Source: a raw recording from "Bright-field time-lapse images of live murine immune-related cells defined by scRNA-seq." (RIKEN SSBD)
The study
The depositors filmed single live mouse cells without labels, then isolated each with an automated cell picker and profiled it by single-cell RNA sequencing, which gave its type. One set covers three cell lines (T cell, leukemia, hematopoietic progenitor), the other primary blood CD4+ T, CD8+ T and B cells. The collection pairs bright-field movies with sequencing-defined cell types.

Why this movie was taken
It is one recording of many, not chosen for any event. It shows one cell assigned to the T cell line; the lines were apparently imaged as a mixture (inferred from the file name). Greyscale transmitted light, one focal plane, 20x objective; brightness is optical contrast and depends on focus, not a reporter. 30 frames, 1 min apart, 0 to 29 min. The field is 32 x 32 µm, enlarged 4x from 100 x 100 pixels (0.08 µm per pixel as shown), so fine detail is limited. The crop appears re-centred on the cell in each frame (inferred), so travel cannot be read. No treatment is recorded; medium, temperature and substrate are unknown.

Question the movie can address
What do the outline, size and internal texture of this cell look like over 29 min, and do they change?

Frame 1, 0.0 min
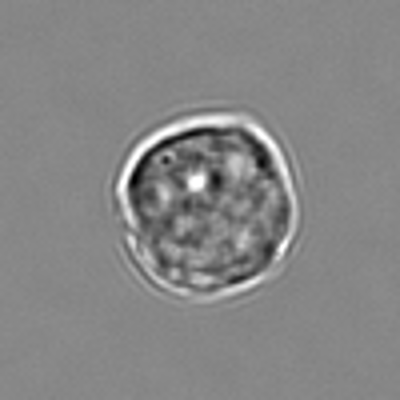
This is a single mouse lymphoid cell, later assigned by its transcriptome to a T cell line. A thin actin cortex beneath its plasma membrane sets its outline, surrounding a nucleus and a shell of cytoplasm with mitochondria, vesicles and sometimes lipid droplets. In T cells generally, cortical tension keeps an unattached cell round, while local actin assembly or myosin contraction pushes out ruffles, blebs or a polarised front and rear. With no recorded stimulus, the movie probes baseline behaviour: how stable the outline, size and internal organisation stay over 29 min.

The cell now looks intact and rounded but not perfectly spherical. It measures about 14 µm across, well above the 6–8 µm known for resting mouse T cells and consistent with a growing line. Its continuous refractile edge suggests an intact membrane, though it cannot prove viability. The flattened, slightly cornered contour and a small step along one flank hint at uneven cortical tension or a shallow membrane fold. There is no uropod, large bleb or cleavage furrow. Inside, a compact, strongly refractile body, probably a lipid droplet or dense vesicle, and a small ring-like granule lie among mottled organelles. No nuclear boundary is clear, so nuclear position and cell-cycle stage remain open.

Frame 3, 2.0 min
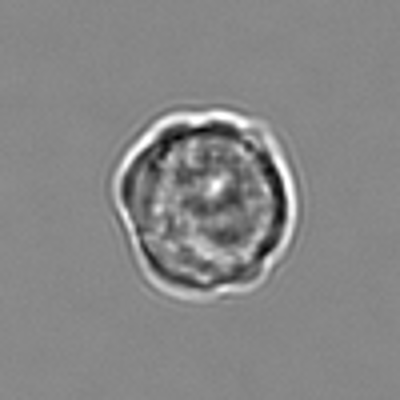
The cell is actively reshaping its surface, so the cortex is not simply holding a static sphere. Its outline was still fairly round at 1 min, apart from a notch on the flank that already had the step. By 2 min it has several broad, shallow lobes separated by indentations. Overall width stays near 14 µm, which argues for local redistribution of membrane and cytoplasm rather than obvious swelling or shrinkage.

The lobes overlie a smoother peripheral zone, while the granular contents now form a rounder mass inside it. Probably, myosin-driven pressure is pushing organelle-poor cytoplasm into low blebs where the cortex is weak; actin-driven ruffles could look similar. The inner mass may include the nucleus, but its border could also be the cortex seen at another focal height.

The refractile body stayed strong at 1 min, then appears fainter and more central. The ring-like granule is no longer evident. Cell rolling or a focus shift could explain both, so neither shows transport or loss of an organelle.

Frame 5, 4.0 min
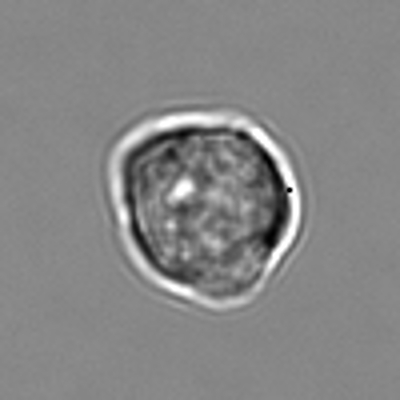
The cell is merging its several shallow lobes into a smoother contour with one broad bulge. By 3 min most indentations had relaxed, leaving a step beside the low lobe already present at 2 min. By 4 min that lobe, or a new one in its place, projects further and has a rounded tip. Cortical actomyosin has probably recovered tension elsewhere while pressure pushes cytoplasm through a softer region. Blebs in other cells usually retract within a minute or two (PMC4632591), so a slow bleb or an actin-driven protrusion would both fit. Mottled material fills the bulge, so it is not an organelle-free bleb. One bulge does not establish polarity.

The refractile body is strong again at 3 min, then elongated and closer to the flank opposite the bulge. Its return supports focus or rolling, rather than loss, as the cause of the earlier fading. A dark granule near the cortex is sharp at 3 min and fainter at 4 min. The cell's mean projected diameter rises by about 0.4 µm between 3 and 4 min. The inner edge of the halo moves outward almost as far, so a thicker halo is not the whole explanation; the bulge itself, flattening or tilt could account for it without swelling.

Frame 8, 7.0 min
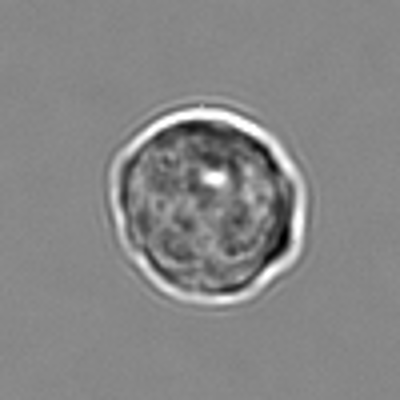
The cell has largely taken back its single bulge and returned to a rounder shape, so the protrusion was transient and did not become a lasting front or uropod. It narrowed at 5 min and broadened again by 6 min, then merged into the contour within the next minute. Probably, actin refilled the cortex beneath the bulging membrane and myosin pulled it in. Rolling the bulge out of profile could look similar.

By 6 min a dark boundary separates a smoother, paler cap from the granular body, where mottled material had filled the bulge two minutes before. A bleb holding organelle-poor cytoplasm therefore becomes more plausible. Its persistence from at least 4 to 6 min still fits a slow bleb or an actin-driven protrusion.

Remodelling continues elsewhere: a low lobe appears on the neighbouring flank at 6 min and remains, beside an indentation. The cell's mean projected diameter is now almost 15 µm, against about 14 µm in the first minutes. The increase remains after the bulge is absorbed, so the bulge alone does not cause it; a slightly flatter cell, tilt or real volume gain would look alike in one plane. The refractile body persists throughout, about 2 µm from the centre, but swings sideways along the side away from the bulge. The dark granule is sharp only at 5 min, as expected from focus or local movement.

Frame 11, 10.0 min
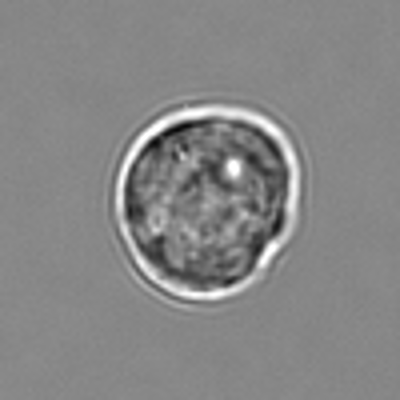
The cell keeps remodelling its cortex but settles into a smoother, nearly round shape, so the low lobe carried over from the last interval also fails to become a stable front. At 8 min the surface is at its most angular, with that flank drawn to a blunt point and a second bulge beside it, close to where the earlier large bulge had been absorbed. By 9 min most of the contour has rounded up, leaving a small lobe bounded by a notch. At 10 min the lobe is gone and one shallow indentation remains on that side. Cortical contraction probably reabsorbed the lobe, with the indentation marking locally folded or more strongly contracted cortex. Being one-sided, it gives no evidence of a cleavage furrow.

The repeated activity on this flank could reflect a persistently weak cortical region, though rolling could bring different regions into profile. Mean projected diameter falls slightly, from about 14.8 to 14.4 µm, as the cell rounds up, so there is no progressive swelling here. The refractile body persists, and a ring-like granule near the opposite cortex is clear again at 10 min. If it is the one seen at the start, it had left focus rather than been lost.

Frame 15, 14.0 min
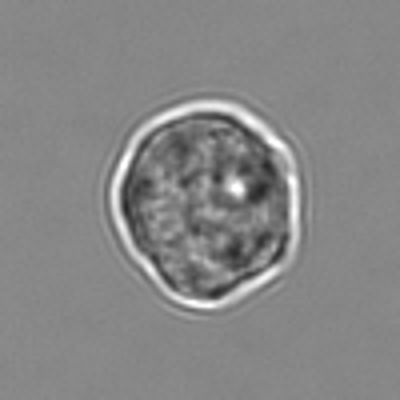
The cell resumes cortical remodelling almost at once, so the rounding at 10 min was a pause rather than a settled state. By 11 min its contour is angular, with a smooth, pale cap beyond a dark boundary. At 12 min a small bulge stands beside a sharp notch and creased surface on the repeatedly active flank. It merges into the contour by 13 min, leaving an irregular, flattened stretch that smooths by 14 min into broad lobes and shallow indentations.

The small bulge's brief life fits a bleb retracted by actomyosin better than the earlier, slower bulge did; the creases may be slack membrane gathered during retraction. A small ruffle remains possible. No lasting front, uropod or furrow forms, and the slight final elongation does not establish swelling.

A second small refractile granule appears to approach the larger body through 12 min, then becomes indistinct. Their changing projected spacing could reflect rolling or organelle movement.

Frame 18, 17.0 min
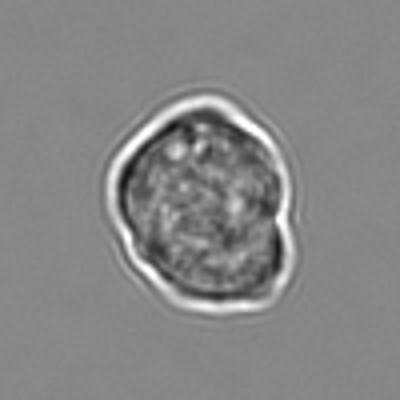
The cell deforms more strongly now, with cortical contraction probably cinching one flank while cytoplasm is pushed into the neighbouring surface. By 15 min it is clearly longer than wide, about 16.5 by 14 µm, with a blunt apex beside a step. At 16 min that step has smoothed, while one flank hollows beside a small, pale lobe. By 17 min the hollow is a sharp notch and mottled material fills a broader lobe, consistent with a growing bleb or a fold pinched by actomyosin. The lobe brings the longest dimension to about 17 µm, the greatest so far, while the width holds near 14 µm. A much shallower dip lies on the far side, but the pair is too unequal, with no visible separating chromosomes, to call a cleavage furrow.

The refractile body moves toward the apex and at the same time crosses the long axis to the side opposite the notch, appearing as a rod at 15 and 16 min and rounder at 17 min. A rod argues against a single spherical lipid droplet; two touching granules would fit. A small granule, possibly the one lost from view earlier, accompanies it, so rolling or cytoplasmic flow is more likely than independent transport.

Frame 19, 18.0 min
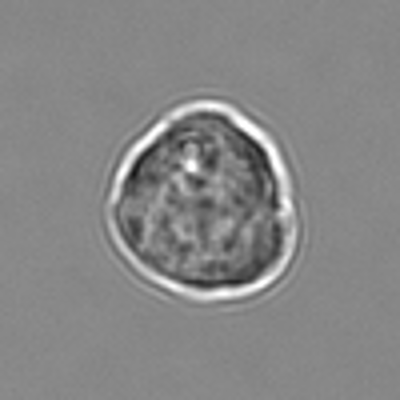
The cell relaxes the pinch within a minute, so the constriction was a brief cortical fold rather than a growing furrow. The sharp notch opens to a small crease at the same place, and the lobe beside it spreads into a broad, smooth flank. The shallow dip on the far side also disappears, which further weakens the case for cytokinesis. Probably, local actomyosin contraction eased while cortex rebuilt around the lobe drew it back into the body. Rolling of the fold out of profile remains possible.

The cell shortens by about 1.3 µm from apex to base and widens by about 0.5 µm, as expected if the lobe's contents flow back into the body. It keeps its blunt apex, now flanked by gentle hollows, so it looks pear-shaped. Projected area falls by about 8%; tilt or a rounder cell standing taller could produce this, so it does not show volume loss.

The refractile body is now compact and intense, lies further from the apex, and has a fainter granule on its apical side. This reversal of its earlier approach argues against steady transport toward the apex and favours rolling or cytoplasmic flow.

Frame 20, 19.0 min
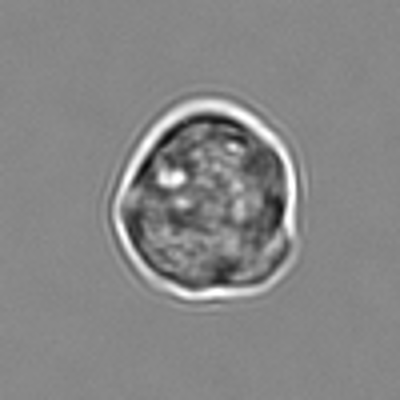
The cell pushes out a low lobe again where the pinched flank had just relaxed, so that relaxation was only a pause. The crease has become a distinct step about 2 µm further from the apex. A shallow indentation marks the lobe's other edge, and a dark boundary separates a paler, smoother cap from the granular body. Probably, membrane and organelle-poor cytoplasm are bulging past a weakened cortex, although a fold seen at another focal height could look similar. The hollows beside the apex fill out and overall size barely changes, favouring redistribution over swelling.

The refractile body now shows two touching bright parts, strengthening the two-granule reading over a single droplet. The pair lies side by side nearer the opposite flank, after lying along the long axis. Other bright granules become distinct near the apex and deeper inside. The pair and the step shift in opposite senses around the outline, so simple in-plane spinning cannot explain both; rolling out of plane or cytoplasmic flow could.

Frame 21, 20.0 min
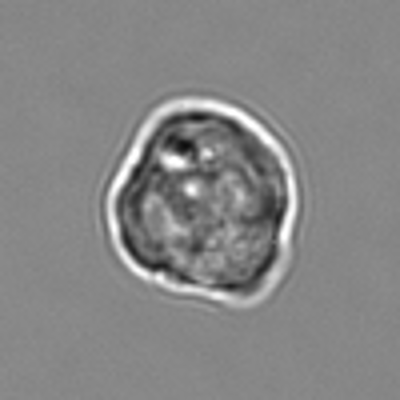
The cell is absorbing the low lobe into a broad corner of its body while the cortex draws in elsewhere. The sharp step opens into a shallow hollow, and granular contents now nearly reach the membrane where the paler cap lay, leaving a thin, soft-edged fringe. A slow bleb being refilled as its cortex rebuilds would fit, though rolling could also bring organelles under that edge. A new hollow beside the apex and a small notch opposite it make the outline more angular, so the remodelling is no longer confined to the usual flank. The cell lengthens by about 1 µm along the line running to the filled corner, with little change across it, as expected from cytoplasm moving into that corner. No furrow forms.

The refractile body moves about 1.5 µm back toward the apex, with a very dark patch now on its apical side. The two bright parts are no longer distinct. The patch could be an adjoining granule or vesicle at another focal height, so the two-granule reading remains unsettled. Neighbouring granules shift in different directions, favouring out-of-plane rolling or internal flow over simple in-plane spinning.

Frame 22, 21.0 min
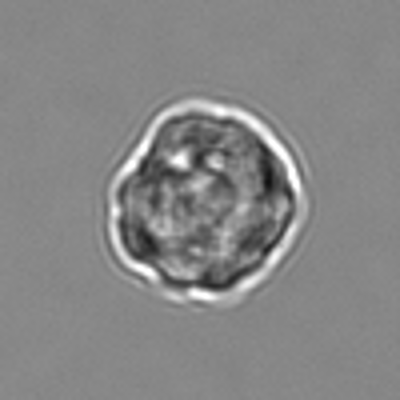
The cell draws in the broad corner that had absorbed the last lobe, so that protrusion also fails to last. The corner becomes a nearly straight edge, while the hollow above it on the same flank fills out into a blunt bulge. Cortical actomyosin has probably tightened at the corner and displaced cytoplasm into the softer neighbouring stretch, though rolling could bring a different profile into view. Elsewhere the hollow beside the apex deepens, and the pole opposite the apex forms a low, soft-edged lobe beside a step. The cell is slightly wider and shorter, which favours redistribution over swelling, and these scattered indentations do not form a furrow.

The refractile body looks smaller, and the very dark patch beside it has gone within a minute, fitting an optical or focal effect better than a lasting vesicle. A neighbouring granule keeps roughly the same spacing from it, while a deeper one blurs. A faint curved boundary now appears centrally; it could be a nuclear edge or a surface fold.

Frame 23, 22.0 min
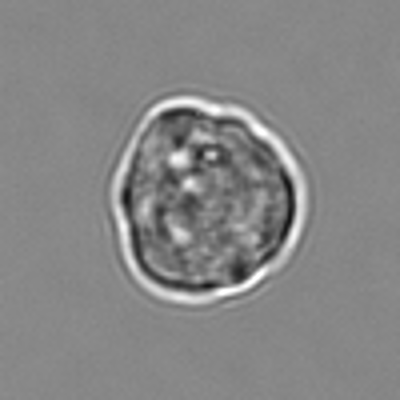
The cell fills out the hollow beside its apex and smooths the pole opposite, so the lobe and step there were also short-lived. The apical hollow becomes a nearly straight edge leading to a rounded shoulder. Contraction has probably eased there while cortex tightens elsewhere: two shallow dents form on the other side of the apex, with faint lines beneath the membrane that could be a fold. The active flank's blunt bulge rounds off, leaving a step below it. Overall size barely changes, and no furrow forms.

The refractile body and its neighbour stay almost in place while the outline changes. Over this minute, that favours local cortical remodelling over large-scale rolling of the cell. The neighbour now has a dark rim, and two deeper granules stand out more brightly; a small focal shift or local organelle movement would fit. The central curved boundary is no longer clear, so it gives no firm evidence of a nuclear edge.

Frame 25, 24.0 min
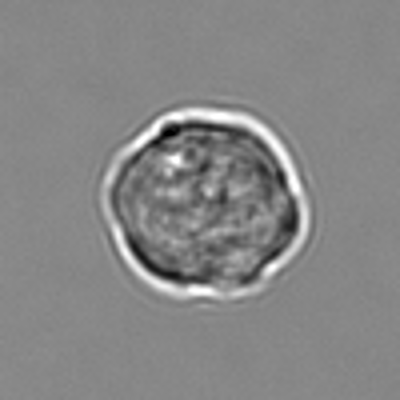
The cell loses its blunt apex and broadens sideways, so even its longest-lived feature, an apex carried since 15 min and pear-shaped from 18 min, was not a stable polarity. By 23 min the active flank has rounded out and the apex has flattened into a broad, smooth cap that ends in a sharp step. By 24 min this step has merged into the contour, while a new one with a dark patch beneath it marks the other side of the cap. The former long axis shortens by about 1 µm and the cell widens by a similar amount, consistent with cortical tension redistributing cytoplasm rather than swelling. A low, soft-edged lobe forms between two shallow dents at the opposite pole, probably a slow bleb or fold.

The refractile body stretches into a streak at 23 min, then becomes smaller, with a faint granule beside it. It stays within about 1 µm of its place at 22 min, so the cell has probably not rolled far. The fading of the deeper granules and the changed texture then fit a focal shift or local organelle movement better. No furrow forms.

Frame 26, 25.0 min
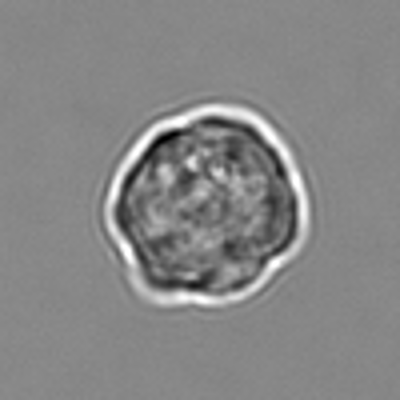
The cell enlarges the lobe at the pole opposite the former apex and raises a second beside it, so remodelling now concentrates there. The dents edging the first lobe move apart as it broadens by roughly 1-2 µm, while pale, smoother material lies beyond a dark inner boundary. A slow bleb filling with organelle-poor cytoplasm would fit, though an actin-driven protrusion or a fold remains possible. Next to the second lobe, the smooth flank hollows inward, probably as cortical tension displaces cytoplasm toward this pole.

The broad cap narrows into a blunt dome, its step shifting about 1 µm, and the dark patch beneath becomes a cortical band, consistent with a tilted fold rather than a discrete organelle. The former long axis regains just under 1 µm with width almost unchanged, which does not establish swelling. No furrow forms.

Several similarly bright granules replace the dominant refractile body, whose identity is now uncertain. Rolling, focus or internal flow could each rearrange them; the dents' opposite movements rule out simple in-plane spinning.

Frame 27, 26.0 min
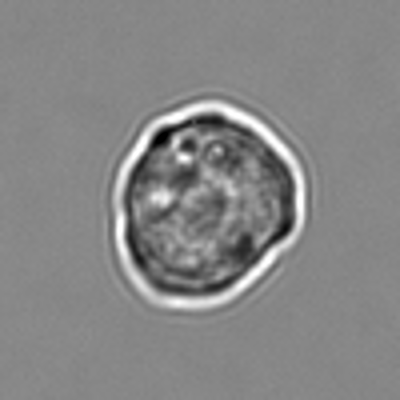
The cell fuses the two lobes opposite the apex into one smooth, rounded pole within a minute, so neither becomes a lasting protrusion. The dent between them disappears and the hollow beside them fills out, probably as cortex rebuilds under the bulging membrane and tension evens out. A thin, paler strip beyond a curved dark line still edges this pole, which would fit a bleb being refilled, though a fold at another focal height could look similar. The dent on the other side survives as a step above a nearly straight edge, and no furrow forms.

The cell narrows by about 0.7 µm and lengthens by about 0.5 µm, which fits redistribution of its contents rather than volume loss, though tilt could contribute. The dome sharpens slightly, and the dark cortical band beside it condenses into a compact patch, still consistent with a fold.

A ring-like granule and a bright–dark pair now stand out beneath the dome, while another bright granule lies deeper along the flank. If these match the earlier granules, they moved in different directions, favouring internal flow or out-of-plane rolling.

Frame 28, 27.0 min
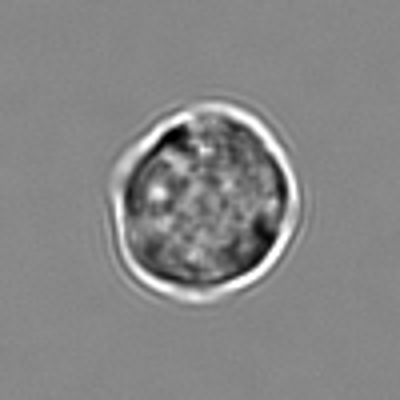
The cell rounds up along the flank that carried the last step, so that feature was also temporary. The step and the straight edge below it fill into a smooth curve, and the opposite pole stays rounded with its paler inner strip less distinct, as expected if rebuilding cortex has absorbed the earlier lobes. Meanwhile the other side of the dome flattens into a faintly hollow edge, ending in a low shoulder with a soft pale fringe. Probably tension there displaces cytoplasm into a new shallow bleb, though a fold seen at another focal height would fit.

The dark patch beneath the flattened edge lengthens toward the dome, still consistent with folded cortex. Another dark patch now touches the membrane where the step closed. Mean projected diameter falls by about 0.6 µm, or 8% in area. The halo keeps its thickness and its inner edge draws in equally, so the silhouette really is smaller; a cell rounding up and standing taller, or tilting, could do this without losing volume.

The bright granule on the flank stays almost in place and looks more compact. The ring-like granule and bright–dark pair are no longer distinct; only one bright spot remains near them. This favours local movement or defocus over wholesale rolling.

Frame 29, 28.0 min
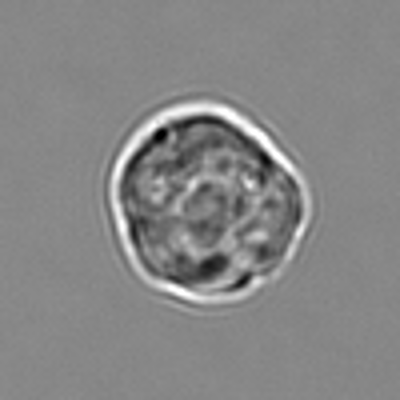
The cell pushes a broad, blunt bulge out of the flank it had only just rounded up, so that smoothing was another brief pause. A nearly straight, slightly hollow edge runs from the dome to the bulge, and a step with a dark patch marks its other side, as would fit cortical tension driving cytoplasm into a softer region between them. Granular material lies inside it without a clear pale cap, so an actin-driven protrusion or rolling remains possible. Meanwhile, the flattened edge across the dome fills out and its pale fringe disappears; the dark patch there shrinks to a compact spot, consistent with a fold opening. The cell widens by about 1 µm, mostly at the bulge, which does not establish swelling.

A rounded central boundary, roughly 4–5 µm across, becomes distinct. It could be part of the nuclear edge, though it looks small for a whole nucleus, or a surface fold. The flank's bright granule fades into two weak spots while another brightens opposite, so focus or rolling probably contributes. No furrow forms.

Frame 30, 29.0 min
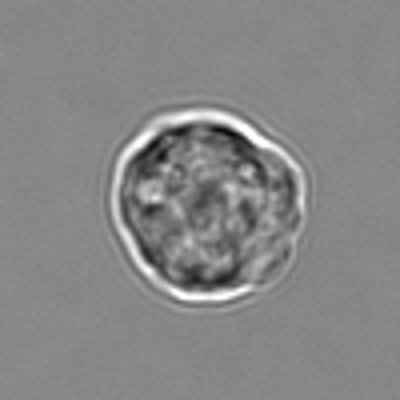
The cell spreads its new bulge along the flank and divides it into two low lobes, so it ends the recording still remodelling its cortex. The straight edge beside the dome sharpens into a notch, a second notch separates the lobes, and the step at the bulge's far end opens into a soft-edged swelling. A dark arc now separates the first lobe from the denser body, which strengthens the bleb reading. Cytoplasm has probably pushed past a weakened cortex, with the notches marking stiffer or folded cortex. Adjacent ruffles remain possible.

The dome flattens and the cell shortens by about half a micrometre without widening, so tilt is as likely as contraction. The central rounded boundary has dissolved into mottled texture, giving no support for a nuclear edge. The bright granule near the dome-side notch moves only about 1 µm, arguing against wholesale rolling.

Over 29 min the cell's mean projected diameter drifts from about 14 µm to about 15 µm, most of it within the first five minutes, while its outline and texture keep changing. No lasting front, uropod or furrow forms.

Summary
A T cell's outline reflects a balance between cytoplasmic pressure and tension in the actin–myosin cortex beneath its membrane. This cell repeatedly shifted that balance. It was rounded at 0 min, formed shallow lobes by 2 min and gathered them into one bulge by 4 min, which it absorbed by 7 min. It was nearly round at 10 min, then raised a small bulge at 12 min that was gone by 13 min. A blunt apex formed at 15 min and lasted until about 22 min. Opposite it, a sharp notch and lobe at 17 min made the cell its longest, about 17 µm, and relaxed by 18 min. The apex flattened by 23–24 min, lobes formed at the opposite pole by 25 min and merged by 26 min, and two low lobes were present at 29 min.

Smooth, pale caps beyond dark inner boundaries fit blebs refilled by rebuilding cortex, although actin ruffles, folds or rolling could contribute. The brightest granule shifted from minute to minute but stayed in the same half of the cell, the half that carried the apex, in every frame to 27 min, so the cell probably did not tumble freely. No feature became a lasting front, uropod or cleavage furrow.

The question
The movie answers this partly. Outline: clearly yes, it changes, from nearly round (10 min) to angular (20 min) to lobed (25 and 29 min), often within one minute. Little of the outline's pattern is still recognisable after about 3 min. Size: mean projected diameter rises by about 0.8 µm, from 14.1 µm over 0–3 min to 14.9 µm over the last ten minutes, roughly 12% in area. Most of the rise comes by 5 min, and brief dips of about 0.6 µm follow, as at 18 and 27 min. The halo is no thicker at the end, so it does not explain the rise, but one focal plane cannot separate flattening or tilt from a gain in volume. Texture: the interior stays granular, but its pattern changes. One refractile body dominates at 0 and 10 min, gains a dark neighbour at 20 min, and no single granule is as strong at 25 or 29 min. Between about 10 and 20 min the brightest granule also moves outward, from about 2 µm to about 4 µm from the centre. Focus and partial rolling prevent reading these changes as organelle loss or transport. The nucleus, travel and the molecular cause cannot be resolved.

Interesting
1. The cell remodels continually without polarising. This could be baseline cortical activity of a growing line, or a response to weak adhesion or handling stress. Two other cells of the line, filmed the same way, also keep reshaping, one with a pointed protrusion and one with several rounded lobes, so this activity is not peculiar to this cell. They share its culture and handling, so the cause stays unknown. In primary T cells, lowering the actin nucleator Arp2/3 reduces cortical tension and promotes blebbing (PMC7028084), so a weak cortex is one candidate. The absence of sustained shrinkage or fragmentation gives no support for apoptosis. Filming labelled actin, myosin and membrane, with ROCK or myosin inhibition and a viability dye, would test this.

2. Protrusions differ in lifetime: one bulge persisted from at least 4 to 6 min, possibly from 2 min, while another was gone within about a minute. Blebs typically expand in 10–30 s and retract in 1–2 min (PMC4632591), so these could be slow and fast blebs, or blebs and ruffles. Bulges also recurred on the same flank, at 3–8 and again at 15–20 min, as a locally weak cortex would allow. Confidence is low with one-minute sampling. Imaging every few seconds would show whether membrane detaches before actin returns.

3. The refractile body looked round, rod-like (15–16 min) and double (19 min), then lost its dominance. It could be clustered lipid droplets or vesicles changing orientation. Confidence is low. Z-stacks with neutral-lipid and lysosomal dyes would separate identity and movement from focus.

